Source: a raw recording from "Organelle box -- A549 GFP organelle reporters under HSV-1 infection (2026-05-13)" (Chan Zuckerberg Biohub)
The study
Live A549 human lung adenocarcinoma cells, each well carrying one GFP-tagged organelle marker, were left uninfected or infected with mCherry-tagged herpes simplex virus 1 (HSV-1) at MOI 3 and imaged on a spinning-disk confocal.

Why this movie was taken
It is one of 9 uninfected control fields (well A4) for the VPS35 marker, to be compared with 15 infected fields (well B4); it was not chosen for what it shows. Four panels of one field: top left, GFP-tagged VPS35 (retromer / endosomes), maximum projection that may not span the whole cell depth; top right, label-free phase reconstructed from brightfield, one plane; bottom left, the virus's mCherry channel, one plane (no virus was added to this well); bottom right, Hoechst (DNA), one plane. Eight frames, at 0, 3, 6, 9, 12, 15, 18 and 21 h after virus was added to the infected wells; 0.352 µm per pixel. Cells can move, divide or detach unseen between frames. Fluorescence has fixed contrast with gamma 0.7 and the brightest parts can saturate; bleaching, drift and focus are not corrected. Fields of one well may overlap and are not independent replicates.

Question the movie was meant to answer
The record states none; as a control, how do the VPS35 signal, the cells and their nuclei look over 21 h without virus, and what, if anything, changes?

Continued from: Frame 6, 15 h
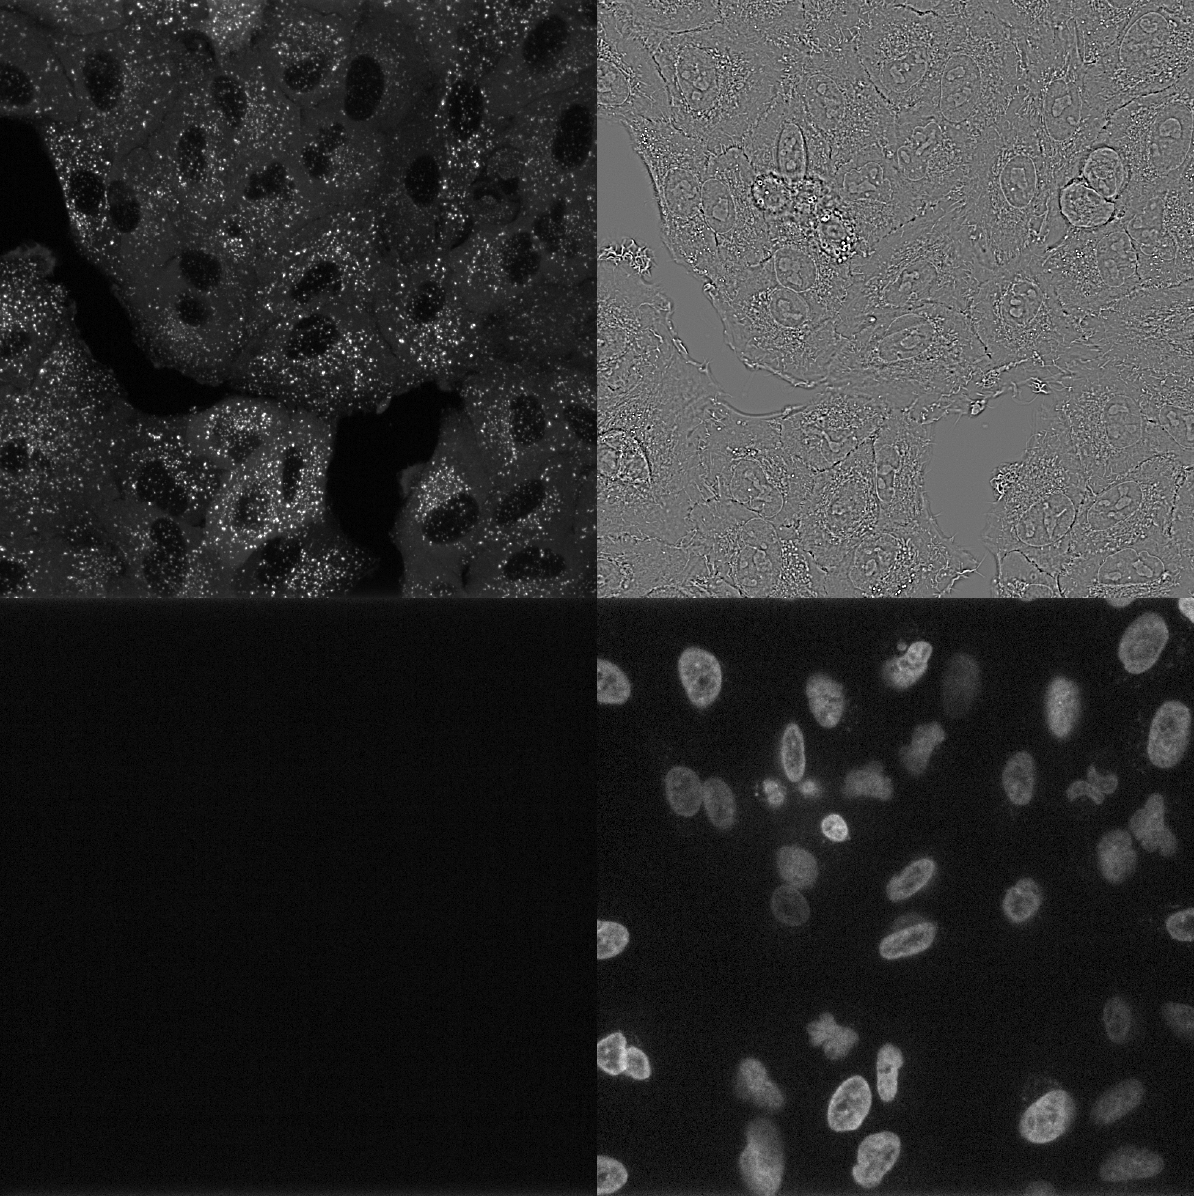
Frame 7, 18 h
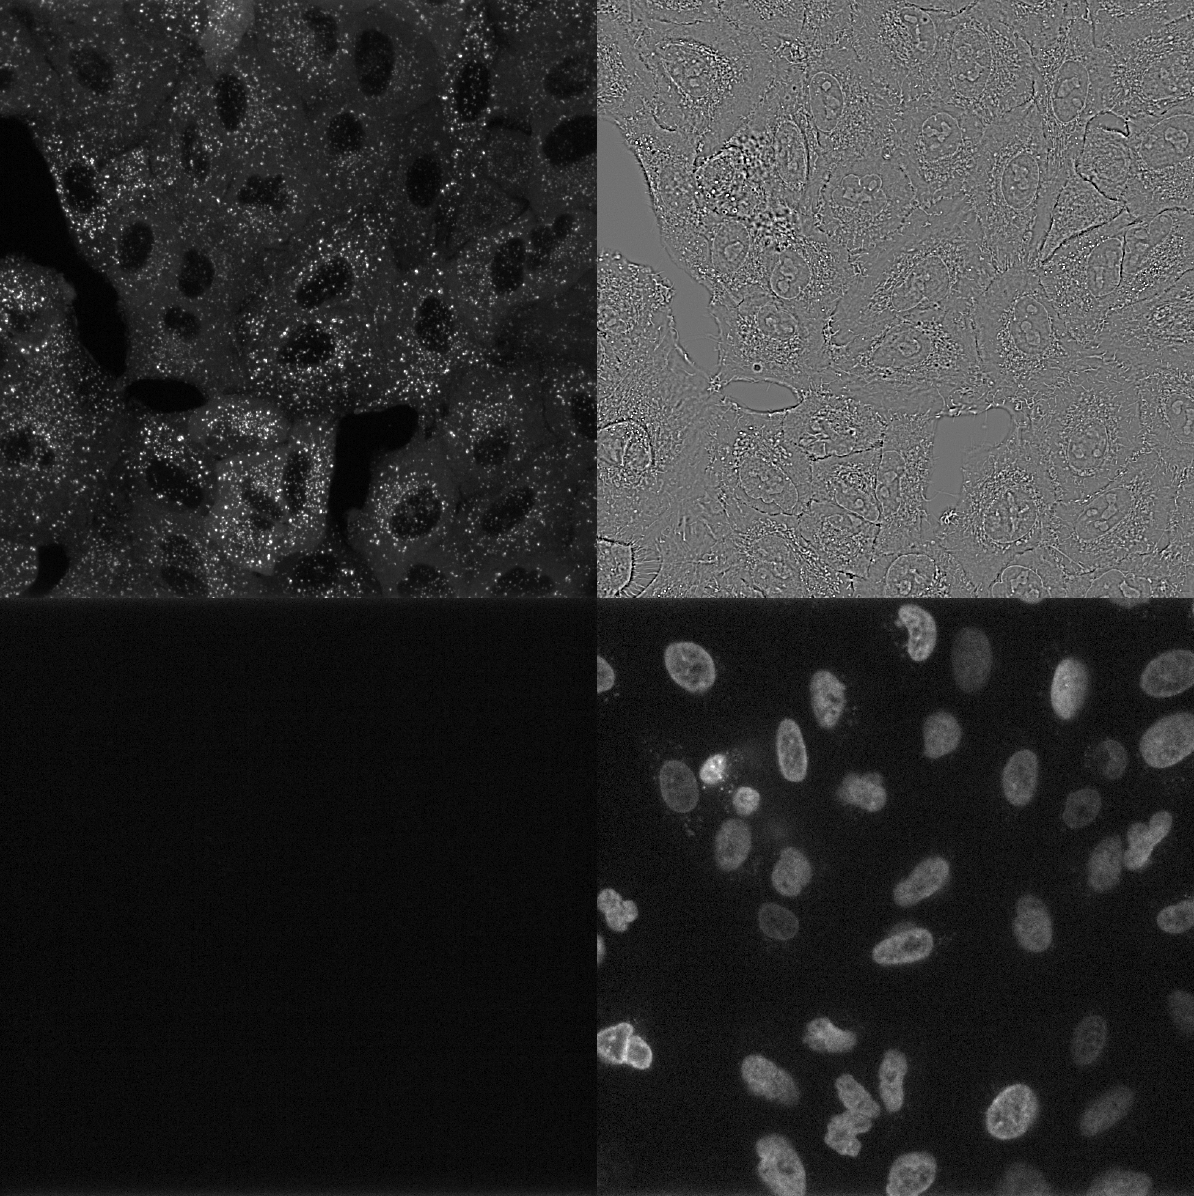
The uninfected sheet is still dividing while earlier daughters re-enter interphase. On the right, the two late-telophase cells have flattened into polygons and their thin, curved nuclei have swollen into ovals, as expected when chromatin decondenses and nuclear import resumes. In the lower island, two lobed nuclei have replaced one large oval nucleus, with a phase-visible cell border running between them: probably a division and cytokinesis completed unseen. Some older irregular nuclei have rounded up, so part of the lobing was probably post-mitotic reassembly rather than lasting missegregation. The kidney-shaped upper nucleus now shows only a small bud, leaving its micronucleus uncertain.

At the lower left corner, another cell has probably rounded for mitosis. Its oval nucleus and VPS35-free shadow have gone, and its sharp, drawn-in edge is joined to its neighbours by radial strands across a new gap. In other cells, CDK1-driven loss of focal adhesions leaves such retraction fibres [PMC9106588]. Its chromatin is not resolved in this plane.

Facing margins have met across the left channel, cutting off a lens-shaped hole of about 28 × 11 µm, and the lower pocket has narrowed. The dying cluster is now a broader granular patch with two compact DNA bodies; neighbours may be engulfing it. Retromer stays punctate, and mCherry stays dark.

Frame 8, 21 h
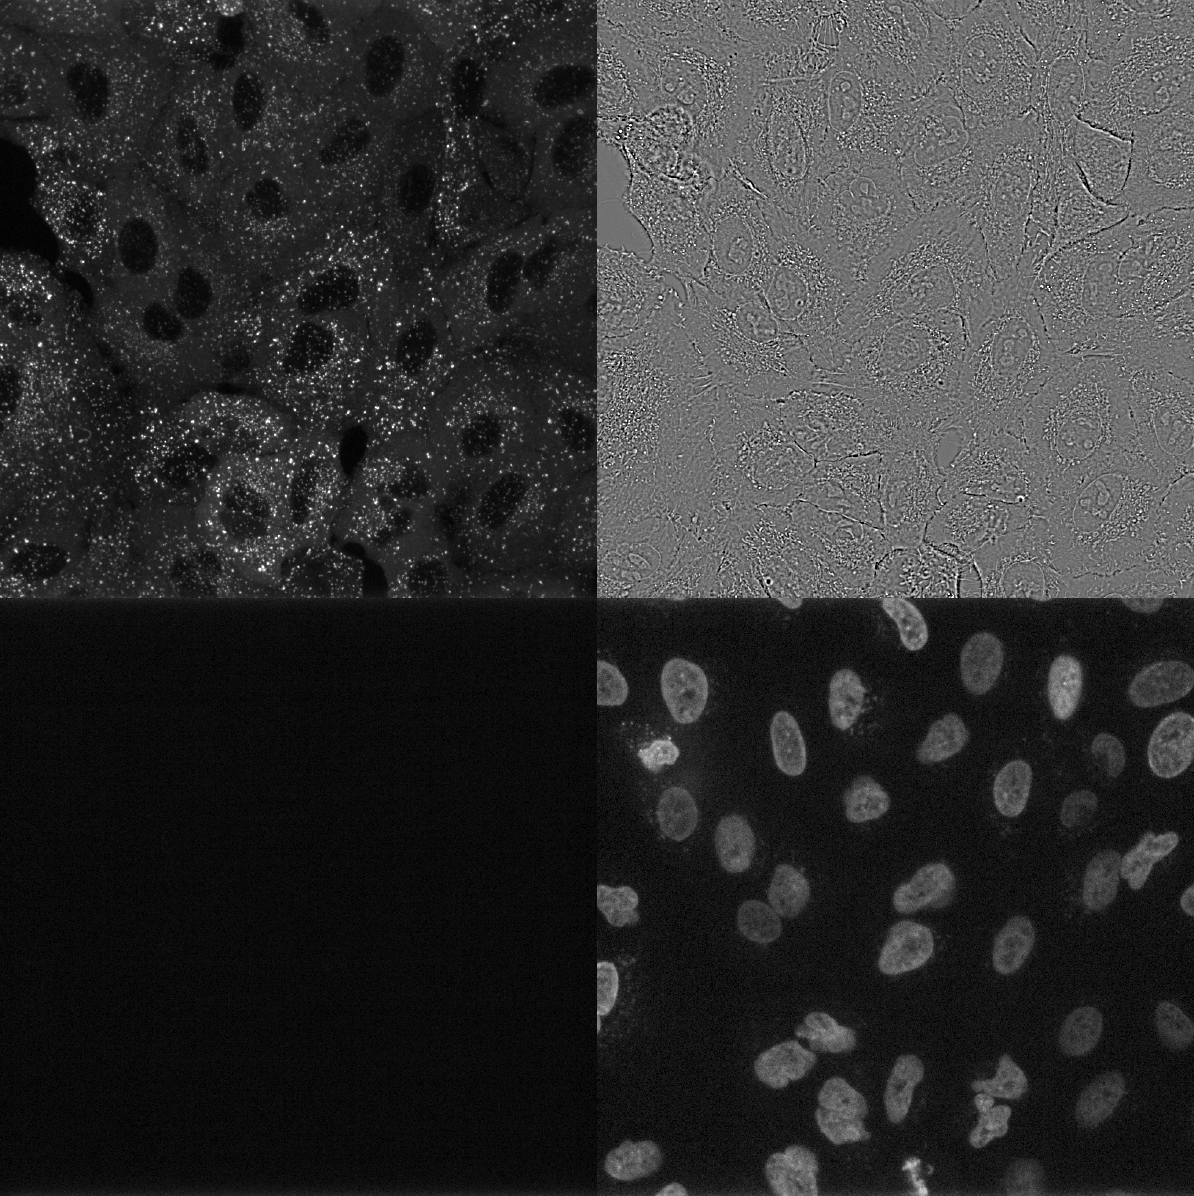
The uninfected sheet is nearing confluence while still dividing: cell-free ground has fallen from about 33% at the start to 3%. At the bottom edge, one cell has entered mitosis: an oval interphase nucleus has given way to bright, narrow, ragged chromatin, probably a prometaphase or metaphase plate seen edge-on. The small new gap beside it, crossed by radial strands, fits mitotic rounding that leaves retraction fibres. A VPS35-bright cell at the upper edge has drawn back leaving similar strands, so it may be rounding too. At the lower left corner the rounded cell's place holds flat cytoplasm again, with one interphase nucleus and part of another beside it: probably its daughters. Above and to the right of the bottom-edge mitosis, two lobed nuclei have replaced one large oval nucleus, another probable unseen division.

The lens-shaped hole is closed and the left channel is a remnant. The dying cluster has slid to that margin as rounded bodies, its brightest DNA moving about 20 µm while the nearest living nucleus moved 9 µm another way and the next hardly at all; this supports debris lying above the sheet and weakens my engulfment idea.

Lobed nuclei in the lower island abut, but a cell border still runs between them. Small Hoechst-positive specks have accumulated beside many nuclei, perhaps dye in lysosomes or engulfed DNA. Retromer stays punctate and mCherry dark: without virus, growth, closure and background death proceed without obvious endosomal reorganisation.

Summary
Retromer cycles between cytosol and endosomes, where it rescues cargo from lysosomal degradation. GFP-VPS35 showed both pools in these uninfected A549 cells: puncta, presumably endosomes, over a cytosolic haze largely excluded from interphase nuclei. That pattern persisted for 21 h while the epithelium reorganised.

From 0 to 6 h, cells bordering the hole in the large island moved in and closed it, and islands began to join. With no mitotic figures visible, spreading and migration best explain this phase. A first unseen division probably fell between 6 and 9 h, and at 9 h a probable binucleate cell showed matched prophase chromatin; by 12 h two bordered daughters had replaced it. At 12 h another cell had scattered condensed chromatin and no nuclear shadow; by 15 h two nuclei occupied its site, alongside a late-telophase pair farther right that had flattened by 18 h. A corner cell probably rounded for mitosis at 18 h, and at 21 h another was in mitosis. Cell-free ground fell from about 33% to 3%.

Two cells already had fragmented DNA at 0 h, probably apoptosis. Their rounded remnants apparently lay above the sheet and stayed in the field.

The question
Partly answered. Without virus, VPS35 stayed punctate from 0 to 21 h, without an obvious endosomal collapse or clustering. Cells spread toward confluence (0, 6, 12 and 21 h), divided (9, 12, 15, 18 and 21 h) and occasionally died (0 to 21 h). Most nuclei stayed oval, but several became lobed from 12 h, so infected fields cannot attribute lobing, rounding or isolated death to HSV-1 without comparison. mCherry was dark throughout.

VPS35 dimmed modestly: median cell signal fell about 30%, puncta density about 14% and typical punctum contrast about 15%, while the field's total GFP changed little (+3%) as cell area grew 45%. Three other control fields of the well also dimmed per area without losing total signal. Spreading into thinner cells explains this better than bleaching alone, although new synthesis could offset bleaching and focus could contribute. One field sampled every 3 h cannot establish rates of division and death.

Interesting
1. Nuclei often look lobed after probable divisions. Some round up: the two from the 12 h mitosis are smoother by 21 h. One at the right stays irregular from 12 to 21 h. Two other control fields also show more irregular nuclei late on, though crowding inflates that measure. This could mean slow envelope reassembly, missegregation or imaging stress; the persistence is fairly clear, the cause unknown. Test with H2B and lamin reporters at 3 to 5 min intervals, with and without Hoechst and reduced light.

2. Neighbouring cells differ in VPS35 brightness and puncta density. Two bright cells in the lower island keep about 1.7 times the typical cytosolic signal from 0 h, and their four probable daughters keep it to 21 h. Inheritance through division suggests stable differences in tag expression, though cell thickness or endosome load could contribute. Test with volumetric imaging, lineage tracking, and EEA1, Rab7 and total VPS35 staining.

3. Dying cells sat beside the hole that closed by 6 h, and their remnants later moved 20 µm while nearby nuclei moved 9 µm or less. Probably they were extruded upward; engulfment remains possible. Test with confocal stacks, a membrane marker, caspase-3/7 and actin reporters, and a caspase inhibitor.

4. Hoechst-positive specks outside nuclei increase about fivefold by 21 h, and rise in three other control fields. They could be dye in lysosomes, cytoplasmic DNA or engulfed debris. The rise is clear, the cause unknown, and it must not be read as viral DNA. Test with LysoTracker, DNase-treated fixed cells and a no-Hoechst control.

